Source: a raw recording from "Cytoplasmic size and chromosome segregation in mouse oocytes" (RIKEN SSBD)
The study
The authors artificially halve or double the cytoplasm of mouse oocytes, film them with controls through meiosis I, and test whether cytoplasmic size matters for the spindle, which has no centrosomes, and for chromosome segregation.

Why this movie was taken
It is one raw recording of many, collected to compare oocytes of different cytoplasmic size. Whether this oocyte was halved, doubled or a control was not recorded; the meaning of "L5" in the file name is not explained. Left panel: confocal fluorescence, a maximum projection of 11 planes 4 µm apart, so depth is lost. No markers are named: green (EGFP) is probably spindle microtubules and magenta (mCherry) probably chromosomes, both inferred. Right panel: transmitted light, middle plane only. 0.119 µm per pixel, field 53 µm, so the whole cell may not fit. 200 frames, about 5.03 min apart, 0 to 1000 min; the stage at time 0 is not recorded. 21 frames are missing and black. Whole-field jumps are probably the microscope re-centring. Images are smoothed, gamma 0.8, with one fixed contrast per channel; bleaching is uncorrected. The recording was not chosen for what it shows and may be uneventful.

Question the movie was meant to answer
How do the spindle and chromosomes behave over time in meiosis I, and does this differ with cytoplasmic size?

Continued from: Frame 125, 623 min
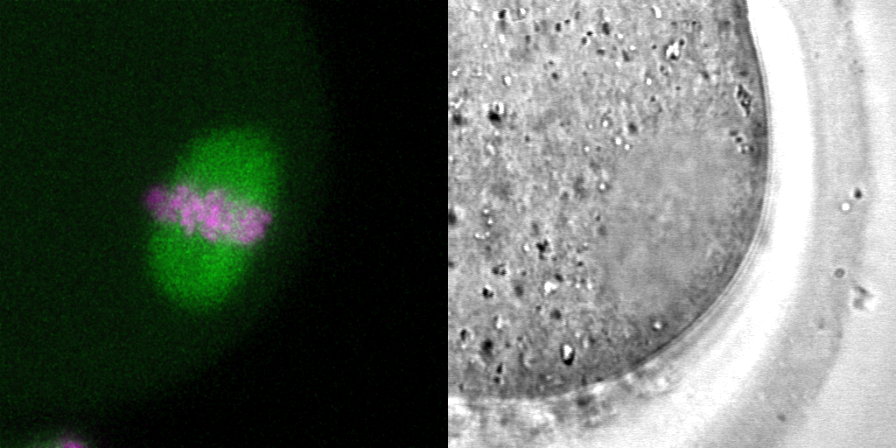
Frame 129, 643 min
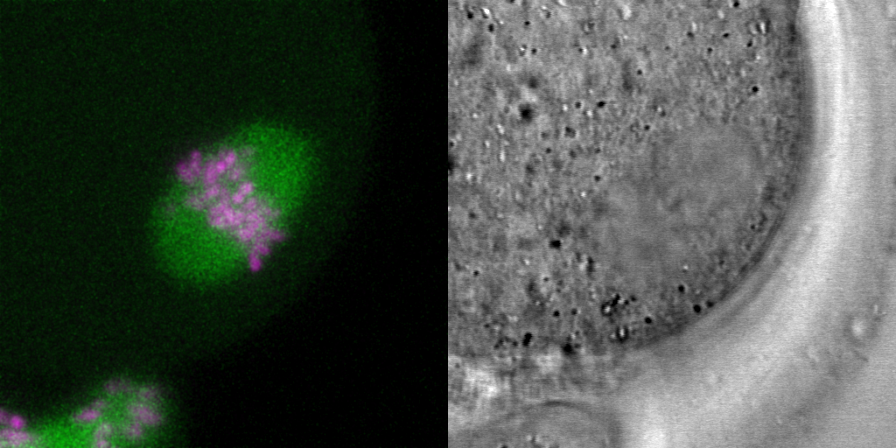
The oocyte keeps its bipolar meiosis II spindle, but its plate does not look compact for long. At 628 min a chromosome-marker extension appears at the plate's cortex-facing end; by 633 min several chromosomes are separately resolved, some as short rods along the spindle axis. Through 643 min they form a ragged band about 8 µm deep, against 5-6 µm at 623-628 min. A tilt that exposes part of the plate's face could do this, and the spindle axis does turn by roughly 20° in projection. Alternatively, some chromosomes are not yet held firmly at the equator. In other mouse eggs, attachments stabilize by the end of prometaphase II and chromosomes then stay within about 2-3 µm of the equator (PMC6680117), so real loosening would mean that this oocyte has not fully settled. Two separated chromosome sets do not form, so this is not anaphase II.

The spindle remains about 21-24 µm long and roughly along the nearby cortex, as expected if assembly and turnover balance while APC/C stays restrained.

The polar body re-enters view by 638 min with condensed, scattered chromosomes in a bright haze of probable microtubules or free marker. It shows neither a clear nucleus nor a bipolar spindle in the visible part.

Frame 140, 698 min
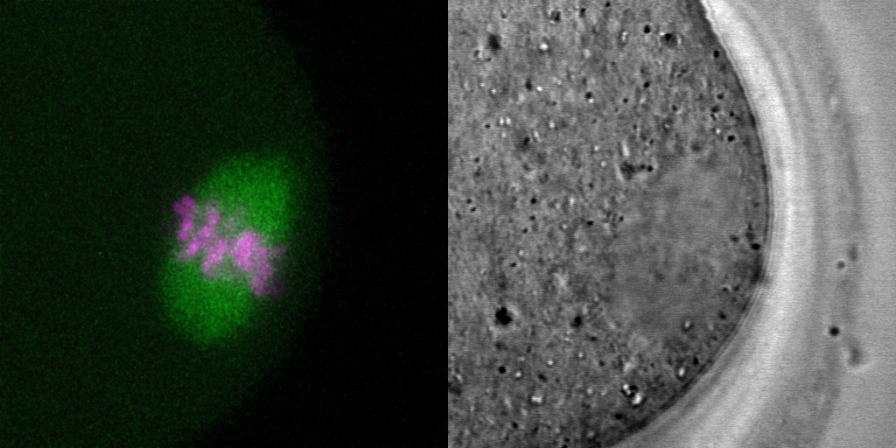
The oocyte keeps a bipolar meiosis II spindle while individual chromosomes still stand apart from its plate and return. At 653-658 min small bodies lie beyond the band on both sides. By 663 min one sits at the spindle margin near a pole, more than 10 µm from the band, and two others project from the band's cortex-facing end. Tilt alone cannot easily explain such isolated bodies, so some chromosomes are probably not stably bi-oriented. That is unusual if this is metaphase II: in other mouse eggs, attachments are stable by then and chromosomes stay near the equator (PMC6680117). Late congression, unstable attachments or sister chromatids parted early could each explain it. By 678 min only one small body lies just off the band, and by 688 min none stands apart. At 698 min short rods remain resolved in a band roughly 6-7 µm deep; no two sets separate, which is consistent with restrained APC/C but does not prove arrest.

The spindle, about 23-26 µm long, now lies closer to the cortex, its projected gap shrinking from roughly 6 to 4 µm, and the granule-poor zone nearly reaches the cell edge. In other mouse eggs, Arp2/3-driven cytoplasmic flow holds the spindle there; rolling of the oocyte could also narrow the apparent gap.

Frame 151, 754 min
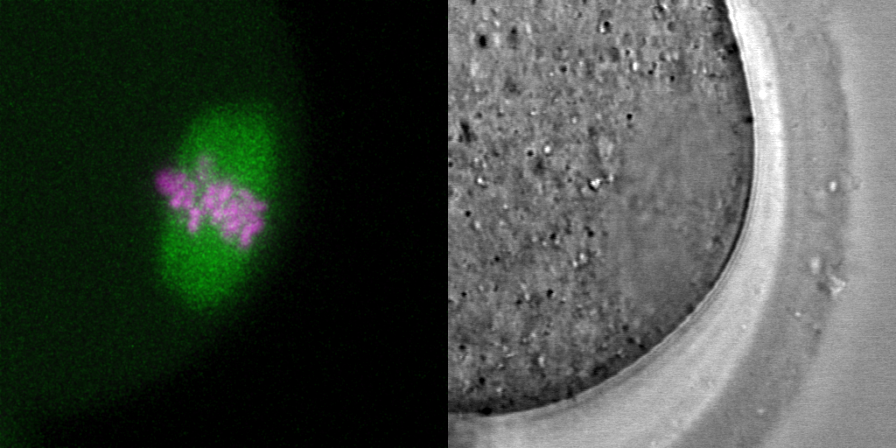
The oocyte maintains its meiosis II spindle while a few chromosomes again leave the plate. At 709 min a rod trails poleward from the band's cortex-facing end. By 719 min one small body lies in each half-spindle, up to about 8 µm out; both are fainter at 724 min and neither stands apart by 734 min. Similar paired outliers appeared at 598 and 653 min. They might be intact chromosomes on unstable attachments, or sister chromatids that separated too early and are pulled singly toward opposite poles; without kinetochore markers or chromosome counts these cannot be told apart, and bodies could also become hidden behind others in the projection. Either way they return, so something still draws them to the equator.

By 754 min the band is about 6-7 µm deep, still ragged, with no split into two sets. The spindle stays about 24-26 µm long, roughly along the cortex and about 3 µm beneath it. Granules become sparse in that gap, and the cortex remains smooth. Together these fit sustained metaphase II with restrained APC/C, without proving arrest.

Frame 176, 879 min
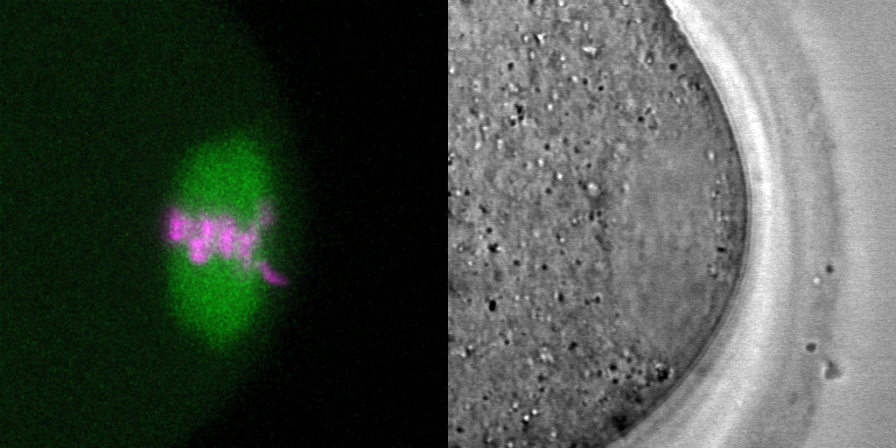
The oocyte remains in metaphase II, with its chromosomes leaving the plate and returning as before rather than aligning progressively worse. The plate opens into a ring-like array at 774 min, probably because tilt exposes its face, then looks like a compact band about 5 µm deep at 794 min. By 814 min thin rods extend into both half-spindles, one pair roughly in line across the plate, and by 819-824 min detached bodies lie 7-10 µm out on one or both sides. They are back by 844-849 min. At 859 min bodies again lie in both half-spindles, one well toward a pole, no farther out than at 598 or 663 min. Most are back by 879 min, but one 4-5 µm rod projects past the spindle margin toward the cortex.

Unstable attachment could explain this, as could weakened cohesion that lets sister chromatids part early; matched thin bodies on opposite sides suggest the latter, without proving it. No two full sets separate, so this is not anaphase II.

The spindle stays about 24-27 µm long, along the cortex. Granules reappear in the 3 µm cortical gap, perhaps carried by flow or into focus, so their earlier clearing was not lasting.

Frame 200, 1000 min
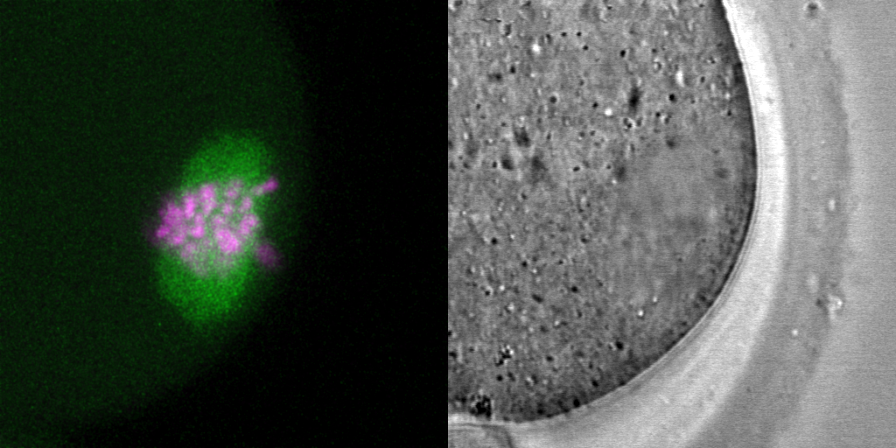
The oocyte is still in metaphase II when the recording ends, after its steadiest spell of alignment. The rod outside the spindle margin at 879 min lies against the band's cortex-facing end by 899 min, and from then to 980 min nearly all chromosomes stay within 4-6 µm of the plate's middle. At 960 min another rod projects poleward from the inner end, with a faint body just off the band in the opposite half-spindle; a compact band, about 5 µm deep, is back by 980 min. Excursions therefore become smaller with time, as if the last unstable chromosomes were settling, though this does not exclude some early sister separation.

From 990 to 1000 min many condensed bodies spread over about 11 µm along the axis, without a gap between two sets. The spindle appears shorter by about 2 µm, and the total projected chromosome signal rises by about a third, as expected when a tilt uncovers chromosomes that had been hidden behind one another. Two short rods at the cortex-facing margin may be true outliers. No anaphase II is visible, consistent with Emi2-restrained APC/C. With its size class unrecorded, this one oocyte cannot show a size effect.

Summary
A mouse oocyte builds its spindle without centrosomes. Chromosomes and acentriolar organizing centres promote microtubule growth, motors sort the microtubules into two poles, and kinetochores then align the bivalents before APC/C releases them. Marker identities here are inferred.

The oocyte starts in prophase arrest with an intact germinal vesicle, which breaks down at 30-40 min. Probable microtubules surround the scattered chromosomes by 65 min and form a bipolar spindle of 30-35 µm by 131-151 min. Bivalents sort slowly, reaching a plate at 367-387 min. Homologues separate from about 407 min and are clearly apart at 417-422 min, with the spindle lying along the cortex. The cortex throws out two bulges; one is retracted by 462 min and the other becomes the polar body, while the spindle turns to cross the new boundary. The furrow then squeezes the central spindle steadily until the visible bridge is lost at 513-518 min.

Without reforming a nucleus, the oocyte builds a second bipolar spindle by 543 min and aligns its chromosomes by 623 min. It remains in metaphase II until 1000 min, though single chromosomes repeatedly leave the plate, least often after 900 min.

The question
This movie answers the question partly. It shows clearly how one oocyte's spindle and chromosomes behave in meiosis I: spindle assembly (65-151 min), prolonged sorting (191-342 min), alignment (367-387 min), anaphase (407-437 min) and cytokinesis (447-518 min). No laggard is visible at 422-467 min, so gross segregation looks orderly. Correct chromosome number is not shown, because the projection hides overlaps and kinetochores are unmarked.

It does not by itself answer whether cytoplasmic size matters, and the size class is unrecorded. The visible cortex does give a hint: between 40 and 220 min its arc fits a circle of about 72-77 µm, near the usual size of a full-grown mouse oocyte, and later, when the cell has changed shape or plane, about 62-67 µm. Three other recordings of the set fit about 53-61 µm, roughly half the volume of this cell at its early diameter. Their meiosis I spindles measure about 22-26 µm, against 33 µm here by the same measure. A larger cell with a longer spindle is what size scaling predicts, but four oocytes of inferred size, filmed on different days and at unknown tilt, are only suggestive. This oocyte is therefore probably not halved; oocytes of known size are needed.

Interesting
1. *Late choice of polar body.* The spindle enters anaphase alongside the cortex, raising two bulges (422 min). One flattens, refills (437 min) and finally collapses by 462 min as the spindle swings by about 20°. In activated eggs in meiosis II, the same sequence comes from an unstable balance between an inward RhoA-driven furrow and an outward Cdc42-driven attraction of both chromosome sets (PMC8448345). Whether meiosis I spindles usually lie parallel to the cortex has been disputed (PMC6168559). The reversals here are clear; the shared mechanism is likely but not shown. Test: image myosin II and active RhoA, and relax one bulge locally.

2. *Chromosome excursions in metaphase II.* Bodies stand up to 8-12 µm from the plate and return (598, 663, 719, 819 and 859 min). This is unexpected, because in other mouse eggs attachments are stable after prometaphase II and chromosomes stay within about 3 µm of the equator (PMC6680117). No detached body was found in sampled meiosis II frames of a smaller oocyte recorded the same day. Unstable attachments and early sister separation both fit; paired bodies in opposite halves hint at the second, but confidence is low. Test: track labelled kinetochores in 3D, count chromatids and perturb Aurora B/C.

3. *Unequal second spindles.* The oocyte becomes bipolar about 25-30 min after bridge loss, against roughly 90-120 min after nuclear breakdown. Faster bipolarization in meiosis II has been tied to cytoplasmic factors such as Prc1 (PMC7253481). The polar body, despite its bright half-spindle, forms no comparable spindle; it may lack such factors or organizing centres. The contrast is fairly clear, the cause uncertain. Test: measure Cdk1 activity, Prc1 and organizing-centre proteins in both, and transfer oocyte cytoplasm into polar bodies.

